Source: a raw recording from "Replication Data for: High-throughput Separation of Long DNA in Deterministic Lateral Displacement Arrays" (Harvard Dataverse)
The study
The authors drive purified, dye-stained DNA by pressure through PDMS micropillar arrays designed to sort by size, and test how DNA length, concentration and flow speed affect its sideways position. There are no cells or enzymes; motion is passive transport.

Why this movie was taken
It is one of a series on a mixture of phage T4 DNA (166 kbp, 8 µg/mL) and phage lambda DNA (48.5 kbp, 24 µg/mL), recorded at several pressures, at array inlet and outlet, with each DNA in its own recording. This one is the inlet at 200 mbar (mean speed in the gaps about 1400 µm/s), 1x TE buffer with Pluronic, 22 °C. Grey is widefield Cy5-filter fluorescence of YOYO-3-stained lambda DNA; T4 DNA is not shown. Pillars are unstained (pitch about 18 µm, gaps 2.8 µm, row shift 1/50). Sample is fed along one side, next to DNA-free buffer; flow is inferred to run bottom to top. 10x, 1.6 µm/pixel; 148 consecutive frames, 101.7 ms apart, 100 ms exposure, 0 to 14.96 s. When flow was started is unknown. Moving DNA is motion-blurred, and apparent pattern motion may be aliased. Lightly smoothed, fixed contrast, gamma 0.7.

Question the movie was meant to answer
Where across the array is the lambda DNA as it enters at this pressure, and does that vary over the recording?

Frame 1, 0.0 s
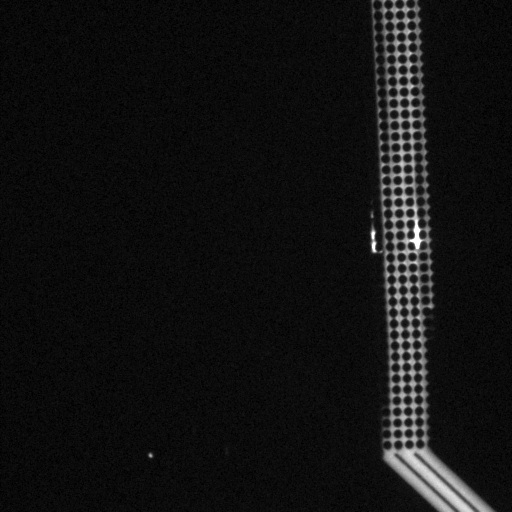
This is a passive transport system: lambda DNA molecules, each a flexible coil roughly a micrometre across when relaxed, are driven by pressure between pillars whose rows shift slightly. In such arrays, small objects generally follow the zigzagging flow, while those above a critical size are bumped along the pillar columns. DNA complicates this because shear can stretch coils. Relaxed lambda coils begin to overlap only near 100 µg/mL (from PMC10893274, in a saltier buffer), so crowding should be modest here. The recording asks where lambda enters at 200 mbar and whether that position holds; T4 is present but unseen.

Flow is already established. YOYO-3-stained lambda leaves the oblique feed channels and fills a continuous stream about four pillar columns wide (roughly 70 µm). One side is the channel's side wall, as the T4 recording of this view shows; the other faces dark, essentially DNA-free buffer filling the rest of an array roughly 530 µm wide. Along most of the view the stream's edges lean with the columns, but that alone does not show bumping, because DNA staying within one lane does the same. The 1400 µm/s speed holds only in the gaps; flow slows in the open spaces, so molecules probably pass very roughly three to five pillars per exposure, and the glow reports time-averaged DNA density, not individual coils.

Two much brighter, elongated deposits, one inside the stream and one just outside its buffer-side edge, are probably DNA snagged on pillars. The outer one hooks beneath a pillar and thins upward, consistent with a tail drawn downstream by the inferred flow. Later frames must show whether they stay anchored.

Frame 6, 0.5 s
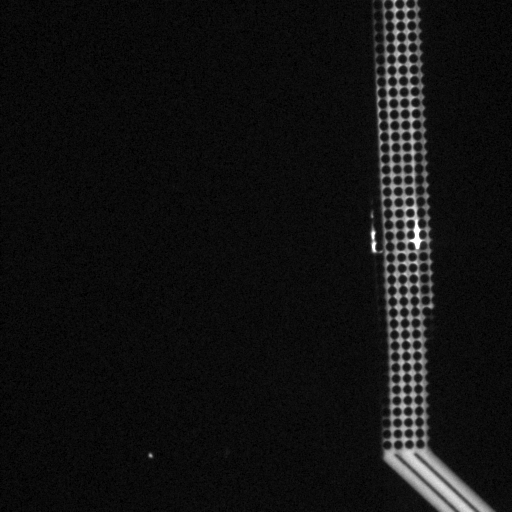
The lambda stream keeps its overall position, but its DNA content is uneven in the lanes facing the buffer. Dim stretches several pillars long appear and shift along the outermost lane from frame to frame, and the next lane inward is dim too, far downstream, for the first few tenths of a second. By 0.5 s the outermost lane's far downstream part is dimmer than before, while a faint haze of DNA has appeared just outside the stream, upstream of the outer snagged deposit. The glow in the feed channels and the first rows stays nearly constant, so a pressure drop or a change in the whole feed is unlikely. More probably, the boundary between sample and buffer wavers inside the array, or a few molecules switch lanes there. The bright and dim stretches drift downstream, which supports the inferred flow direction.

Both bright deposits hold their place and shape while flow continues, which supports the idea that they are DNA anchored on pillars. Neither has visibly grown or shed material. Half a second is too short to tell whether the edge variation is random or recurring.

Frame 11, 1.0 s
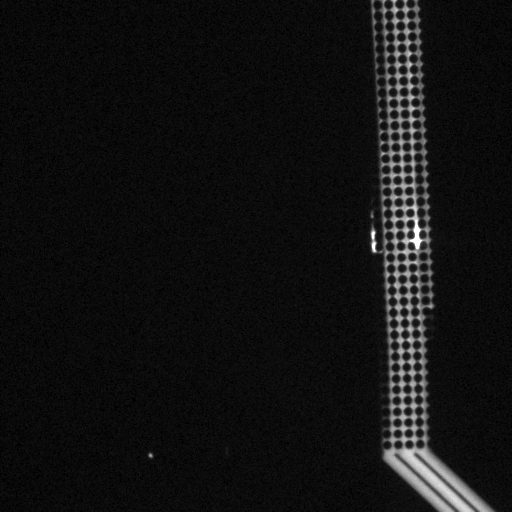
Lambda DNA keeps entering in the same stream, while the DNA content of its buffer-facing lanes goes on fluctuating. The far downstream part of the outermost lane, dim at 0.5 s, is filled again by 1.0 s, and the haze just upstream of the outer deposit has largely gone, although DNA is creeping back along the first few rows. Both changes therefore reversed within half a second, which fits brief fluctuations at the sample-buffer boundary better than a lasting lane shift. The lanes are nearly steady close to the inlet.

Two fixed features bear on transport mode. At the buffer side, the fringe lane loses most of its DNA within the first four rows. At the other side the stream is bounded by the channel's side wall; about 13 rows in, the wall steps outward and opens an extra lane, which DNA enters through one bright gap. The same step appears in the T4 recording of this view and in lambda recordings at other pressures, so it belongs to the device. Together, the stream gives up a lane at the buffer and gains one at the wall. That net shift across the columns is opposite to bumping, which would carry DNA along columns leaning toward the buffer, and is what DNA following the fluid would do.

Both snagged deposits remain anchored, with no clear growth.

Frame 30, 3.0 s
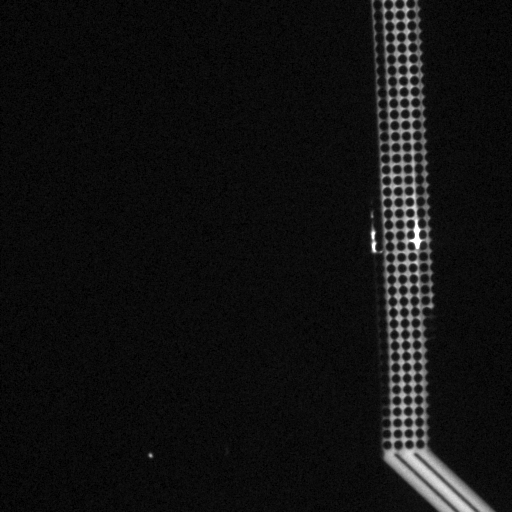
Lambda DNA is still entering in the same place, with evenly filled lanes near the inlet, so 3 s of flow at 200 mbar has produced no lasting sideways shift. Variation is strongest toward the buffer. In the fringe lane a first pulse of DNA runs toward the outer deposit at 1.3 to 1.5 s, and weak signal follows just beyond the deposit around 1.8 to 2.1 s. A second trail is present at 3.0 s, running from the first rows up to the deposit. This recurrence favours repeated fluctuation at the sample-buffer boundary over a single disturbance. The trail also suggests how the outer deposit formed: occasional molecules in that lane probably run into its pillar and snag. It has not clearly grown, though.

Far downstream the outermost lane still carries dim stretches, and the next lane inward brightens and dims as well, so the unevenness reaches at least two lanes into the stream there.

The inner deposit keeps its place and shape throughout; it is saturated, so a small gain in mass would be hidden. The neighbouring lanes were not visibly diverted.

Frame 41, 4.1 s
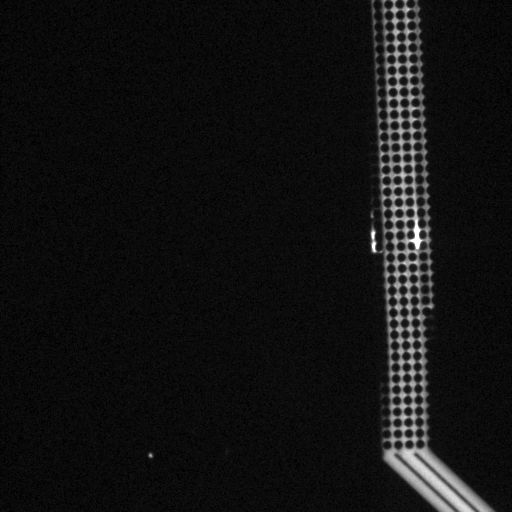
Lambda DNA is still entering in the same stream, and the buffer-side fluctuation has now moved past the outer deposit. The faint DNA trail leading up to that deposit at 3.0 s is followed by a stronger pulse at about 3.5 s, which clears the upstream rows by 3.8 s. Weak DNA signal appears in the same lane just downstream of the deposit from about 3.5 s and is clearest at 3.9 to 4.1 s. This order fits the inferred flow and shows that the snagged DNA does not seal off its lane. If molecules do get caught there, as I suggested, at least some probably still slip by.

The timing is informative: the pulse takes about half a second to go from the middle of the trail to a few rows beyond the deposit, roughly 300 µm. That is close to the expected average flow, which is slower than the speed in the gaps, so the DNA need not be held long at the snag.

The lanes near the inlet stay evenly filled, while farther downstream the buffer-facing lanes still brighten and dim. Both deposits hold without clear growth.

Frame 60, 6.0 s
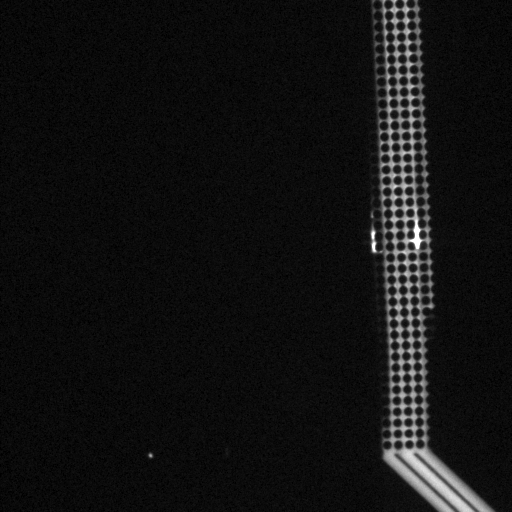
Lambda DNA still enters along the same path after 6 s, and the clearest variation remains the stop-and-go passage of DNA through the fringe lane beside the buffer. The faint DNA trail upstream of the outer deposit, mostly gone at 4.1 s, has come back more than once in this interval. It is visible along much of the lane around 5.4 s, and by 6.0 s it is clearest in the rows just before the deposit and weak closer to the inlet. Such repeated returns make a one-off disturbance unlikely. They fit pulses of concentration carried along the sample-buffer boundary, though what makes the pulses is unknown.

The feed channels and the first rows stay evenly filled through these returns, so the whole feed is probably not pulsing. Farther downstream, the stream's two buffer-facing lanes, and more weakly the lanes inside them, also carry bright and dim stretches. Fluctuation therefore grows along the array rather than arriving ready-made. Both deposits keep their place and shape. If passing molecules do snag on the outer one, capture is too rare, or too well balanced by loss, to show as growth here.

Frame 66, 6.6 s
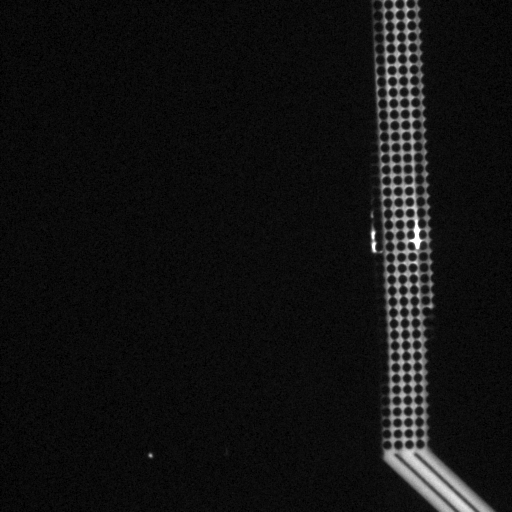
The weak DNA supply in the fringe lane has again moved past the outer deposit, repeating the order seen between 3.0 and 4.1 s. The trail that filled the rows just upstream of the deposit at 6.0 s has largely faded by 6.6 s, while faint DNA signal in the same lane persists beyond the deposit and by about 6.3 s reaches several pillars downstream of it. Another passage in the same order strengthens the view that the lane receives successive pulses and that the snagged DNA lets at least some molecules by. It again takes a few tenths of a second, as expected once slower flow between rows is included.

In the main stream, a bright stretch also travels downstream along the second lane from the buffer between about 6.3 and 6.7 s, so carried concentration changes are not limited to the fringe. Close to the inlet the lanes are steady, and both deposits are essentially unchanged, so lambda's overall entry position remains stable.

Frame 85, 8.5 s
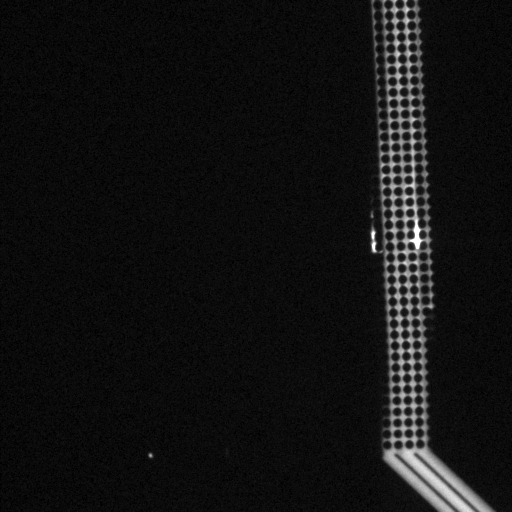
Lambda DNA keeps entering in the same lanes, and the buffer-side fringe goes through another round of uneven supply. At first DNA only creeps along the first several rows; then between 6.8 and 7.0 s a trail runs quickly down the lane to the outer deposit. Weak signal lies beyond the deposit around 7.5 to 7.9 s, and by 8.5 s that lane is nearly empty there while a little DNA shows again in the first rows above the inlet. This repeated order supports pulses that build up in the first rows and are then carried off by the flow. A much weaker pulse follows near 7.8 s, so their size and spacing are irregular.

The stream's outermost lane goes on alternating between filled and dim stretches downstream of the deposits; one bright stretch passes at about 8.2 to 8.4 s. At 8.5 s the lane just downstream of the inner deposit carries a somewhat brighter streak. It could be a trailing DNA strand or a brief local rise in concentration, and one moment cannot decide. Both deposits stay anchored without clear growth.

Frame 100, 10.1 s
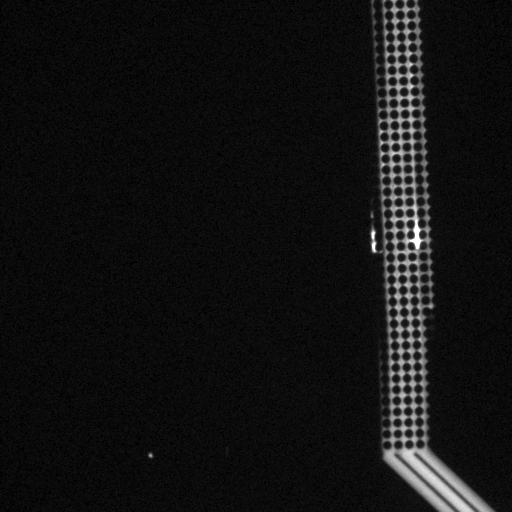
Lambda DNA still enters along the same path, and the brighter streak seen at 8.5 s downstream of the inner deposit was probably a passing rise in concentration. It was strongest at 8.5 to 8.6 s and fading by 8.8 s, and by 9.4 s that lane had returned to about the level of its neighbours or below, while the deposit kept its shape. An anchored strand could also flap or retract, but the loss of signal without visible change in the deposit favours free DNA. Supply in this interior lane therefore varies modestly too, by roughly a tenth.

At the buffer side, one short pulse runs along the fringe lane at about 9.1 to 9.2 s and is gone by 9.5 s. The trail then lengthens again, creeping from the first rows to about ten rows by 10.1 s, as another pulse builds. The main stream's outermost lane is better filled just downstream of the deposits, with its dim stretch now farther along. Neither deposit has clearly grown.

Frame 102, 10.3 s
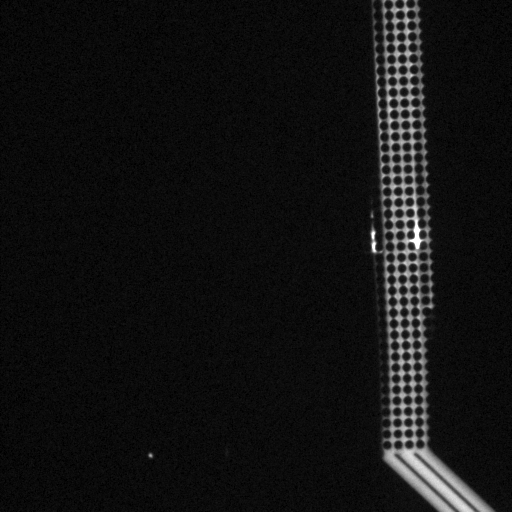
Lambda DNA is advancing in the lanes nearest the buffer. Over 0.2 s the faint fringe trail, about ten rows long at 10.1 s, extends downstream to the base of the outer deposit. In the main stream's outermost lane, and in the lane just inside it, DNA fills most of the stretch beyond the deposits that was dim. The fringe front gains roughly seven pillars, in the inferred flow direction, through an intermediate position. This continuity supports carried concentration pulses rather than whole-lane flicker.

The rate, about 600 µm/s, is what moving fluid should give: 1400 µm/s applies in the narrow gaps, and flow slows where the space opens between rows, so average progress is roughly 500 µm/s or somewhat more in mid-lane. The pulses therefore probably travel with the fluid and its molecules, about three to five pillars per exposure.

The inner lanes near the inlet and both deposits are unchanged, so the stream's entry position holds.

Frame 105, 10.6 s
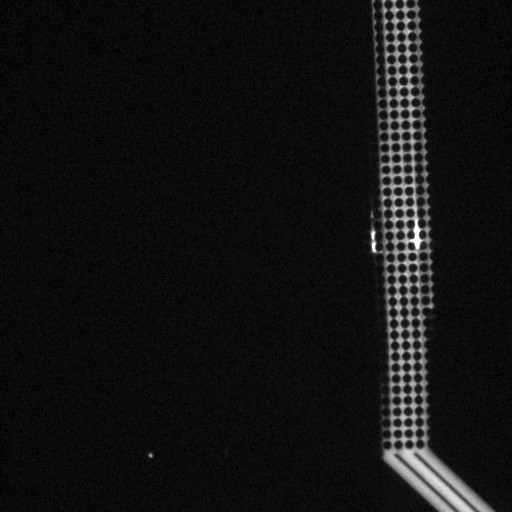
The latest pulse of lambda DNA in the fringe lane has reached the outer deposit and is partly passing it. The trail that joined the inlet rows to the deposit at 10.3 s thins out and is mostly gone by 10.6 s, while a very faint haze of DNA appears around the pillars just downstream of the deposit. This is the same order as in earlier rounds, now seen directly after the pulse's advance, so it supports a short slug of DNA carried along the sample-buffer boundary. The changeover takes about 0.3 s, which suits the average flow speed and needs no special delay at the obstruction. DNA is already extending again over the first several rows at 10.6 s, so the next pulse follows closely.

The deposit's thin downstream strand and its base are unchanged, so neither growth nor shedding is established. The inner deposit holds steady, and lambda's entry position has not moved.

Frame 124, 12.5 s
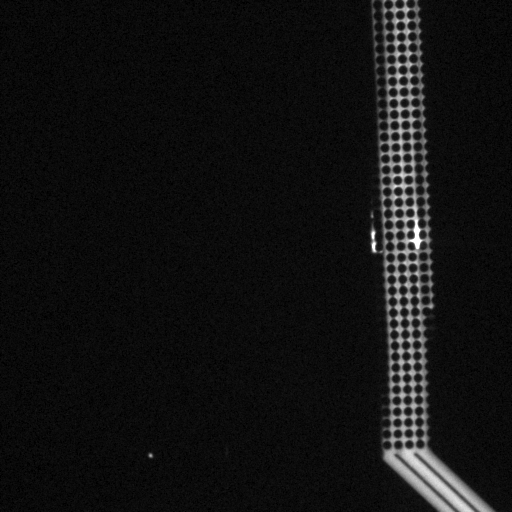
Lambda DNA holds its entry position through 12.5 s, while the buffer-side lanes run through further rounds of intermittent supply. In the fringe lane, two pulses run up to the outer deposit, a strong one at 10.8 to 10.9 s and a weaker one at about 11.5 to 11.6 s. Weak signal lies just beyond the deposit from about 10.8 s and is clearest near 11.2 s, between the two. By 12.5 s the lane is nearly empty apart from the first few rows, so these pulses have probably passed and DNA may be entering again. In the main stream's outermost lane and the lane beside it, dim stretches beyond the deposits alternate with fuller ones, as carried changes in concentration would.

A middle lane just downstream of the deposits is also somewhat brighter near 11.6 s, by about a tenth, and returns to its usual level within half a second. It is not the lane holding the inner deposit, so this was probably a brief concentration rise in free DNA rather than a flexing strand.

Both deposits stay anchored without clear growth. Repeated DNA arrival has therefore caused neither visible clogging nor a lasting sideways shift at this pressure.

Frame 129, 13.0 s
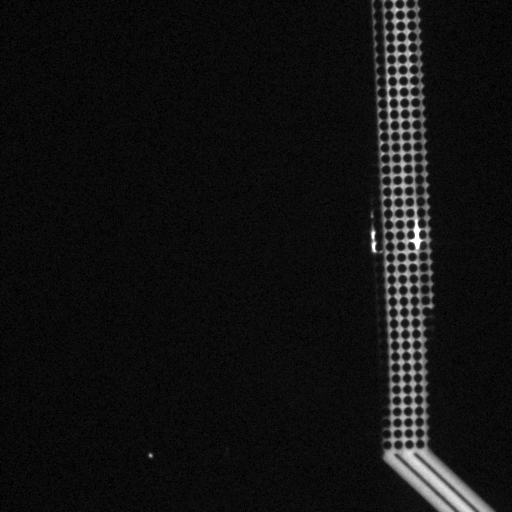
Another pulse of lambda DNA is travelling along the fringe lane beside the buffer, which settles the 12.5 s suggestion that DNA was entering again. The faint trail first creeps, from about five rows to about eight between 12.5 and 12.7 s, then runs on to near the base of the outer deposit by about 12.8 to 13.0 s. The slow start suggests that DNA gathers or spreads sideways into the lane over its first rows, while the fast run is at least as quick as the average flow, so the pulse is then probably carried with the fluid and its molecules. By 13.0 s the trail is faint near the inlet, as if the supply behind it were weakening.

In the main stream, the two buffer-facing lanes remain unevenly filled far downstream of the deposits, while lanes near the inlet stay steady. Neither deposit grows or moves, and there is no clear signal beyond the outer one yet. Lambda's overall entry position is unchanged; what varies most is the amount of DNA toward its buffer-side margin.

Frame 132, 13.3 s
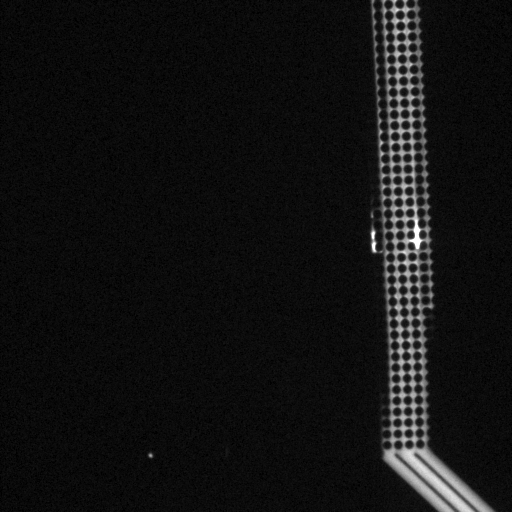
The lambda DNA pulse that was approaching the outer deposit has reached it and is partly passing by. The fringe trail, already weak near the inlet at 13.0 s, fades over the next 0.2 to 0.3 s. By 13.3 s the rows upstream of the deposit are almost empty, while faint DNA outlines the pillars beside and just beyond it. This matches the handover at 10.3 to 10.6 s in order and duration, again fitting a short slug of DNA carried at about the average flow speed. The lane is evidently not sealed by the snagged DNA, though how many molecules are held back cannot be told.

A weak signal remains in the first few rows at 13.3 s, possibly the start of another pulse. Far downstream, the main stream's buffer-facing lanes are still unevenly filled, their dim stretches changing extent. The core lanes, both deposits and lambda's entry position are unchanged.

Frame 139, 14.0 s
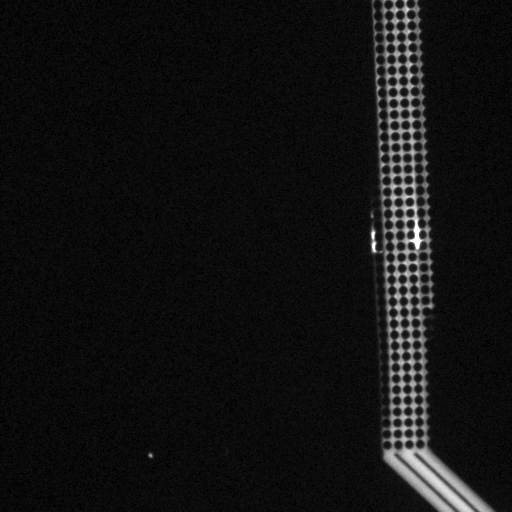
The next large pulse of lambda DNA has run along the fringe lane. Weak signal from the first rows at 13.3 s first lengthens to about seven rows around 13.4 to 13.5 s and partly recedes. Then, between 13.8 and 14.0 s, the trail shoots from about seven rows to the base of the outer deposit. That run of roughly ten rows in 0.2 s is compatible with flow carrying the DNA, whereas the slow, hesitant start shows again that pulses build in the first rows. It arrives about 1 s after the previous clear pulse, with only a weak one between. Intervals in this recording have ranged from under half a second to about one and a half, so supply is irregular rather than driven by a steady oscillation.

The earlier pulse leaves faint DNA just beyond the deposit until about 13.6 s, and this then fades. In the main stream's outermost lane, the dim stretch far downstream shrinks away in the flow direction and the lane refills, as expected if a carried gap in concentration had moved on.

Both deposits and lambda's entry position remain unchanged.

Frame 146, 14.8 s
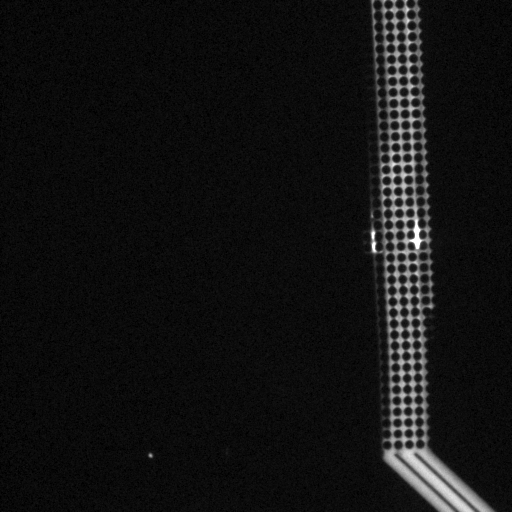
A slug of lambda DNA has passed the outer deposit in the fringe lane, and this is the lane's richest supply of the recording so far. Only faint DNA marks the deposit's downstream side at 14.0 s, but by 14.5 s a weak trail runs roughly eight to ten rows beyond it and is still there at 14.8 s. Unlike the earlier handovers, the upstream rows do not empty: DNA stays on both sides of the deposit, with a second rise at about 14.4 s, so another slug follows closely. That supports an irregular supply and a leaky obstruction. Faint signal also outlines the pillars on the deposit's buffer side, clearest from 14.1 to 14.2 s and again from about 14.5 s, each time as DNA arrives from upstream. Molecules are therefore probably steered around the snag; loose strands are less likely to come and go with the supply.

Both deposits are otherwise unchanged. Near the end of the recording, lambda's entry position has therefore held, with variation mainly in how much DNA the buffer-facing lanes carry. Across the view these lanes lose DNA downstream while the stream fills the extra lane at the wall. This net shift argues against bumping of lambda as a whole, though single paths and the outlet are not seen.

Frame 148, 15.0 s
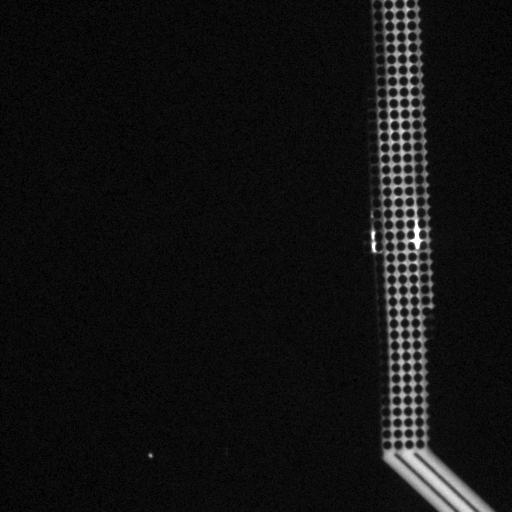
The slug of lambda DNA in the fringe lane is still moving downstream as the recording ends. Its faint leading end, eight to ten rows beyond the outer deposit at 14.8 s, advances about three to four more pillars by 15.0 s through an intermediate position. That is roughly 300 µm/s, slower than the runs seen upstream of the deposit, so the snagged DNA may slow flow in its lane, though such a faint edge is hard to place. Upstream of the deposit the trail weakens, mostly toward the inlet, so supply behind the slug is probably falling again. The signal on the deposit's buffer side also fades after 14.9 s, which again favours passing molecules over loose strands.

In the main stream's outermost lane, a dim stretch reaches farther downstream, as a carried gap in concentration would.

Over 15 s at 200 mbar, lambda has entered against the channel's side wall in the same band about four columns wide, with a steady feed and two anchored deposits. What varies is the DNA content toward its buffer-side margin, increasingly so with distance into the array, for reasons this movie does not reveal.

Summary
Pressure carries YOYO-3-stained lambda DNA from the feed channels into a pillar array whose rows shift slightly. Size and stretching can set whether such coils are bumped along the columns or zigzag with the fluid; the glow reports time-averaged DNA density, not single molecules. Flow was already running at 0.0 s, with lambda in a band about four columns wide between the channel's side wall and nearly DNA-free buffer. That band persisted to 15.0 s, and the feed glow stayed constant to about 1%. The fringe lane beside the buffer instead received about sixteen irregular pulses, 0.4 to 1.5 s apart. Typically DNA crept along the first five to eight rows, then ran to the outer deposit at roughly 600 to 900 µm/s, compatible with flow (for example 10.1 to 10.3 s, 12.5 to 12.8 s and 13.8 to 14.0 s). The strongest came after 14.0 s and was still moving at 15.0 s. Two bright deposits, probably snagged DNA, stayed anchored and unchanged in shape, and DNA appeared beyond the outer one repeatedly.

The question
For entry position, the movie answers clearly. Lambda enters against one side wall, in a band roughly 70 µm wide out of an array about 530 µm wide (walls seen in the T4 recording of this view); frames at 0.0, 4.1, 10.1, 13.0 and 15.0 s show it in the same place. For variation over 15 s, there is no lasting sideways shift, but DNA content fluctuates within a second or so. The fluctuation is small near the inlet and grows downstream, to about 30% in the main stream's outermost lane, 15% in the next and 5 to 10% inside. Relative to the pillar columns, DNA moves away from the buffer: the outermost lane's mean signal falls to roughly a quarter within 40 rows, while an extra lane at the wall fills. That is opposite to bumping and argues against it for lambda as a whole. Single paths, the outlet, T4 and the effect of pressure are not shown here.

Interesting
1. DNA pulses arise in the array although the feed is steady. A small wavering of the sample-buffer boundary could do this. So could elastic flow fluctuations, which make concentration waves in pillar arrays at DNA levels above overlap (PMC10603618), well above those used here. I am sure of the pulses and their growth downstream, not of their cause. Shorter exposures at several DNA concentrations, with a small free dye as control, would separate these.

2. The presumed snagged DNA neither clearly grows nor blocks its lane, and the same two sites also hold deposits in the 100 mbar recording. Signal on the outer deposit's buffer side rises about 0.1 s after each pulse arrives, as if molecules were steered around it. Capture may be rare, or balanced by loss; saturation could hide growth. Confidence is moderate. Longer unsaturated recordings, then DNase in a magnesium-containing buffer, would test growth and composition.

3. About 13 rows in, DNA enters an extra lane through one bright gap. This is a step in the side wall where a new pillar column begins: it lies at the same place in the T4 recording and at 100 and 1000 mbar. The geometry is clear; whether the step itself draws DNA toward the wall is not. Tracer beads of known size would show the local flow.

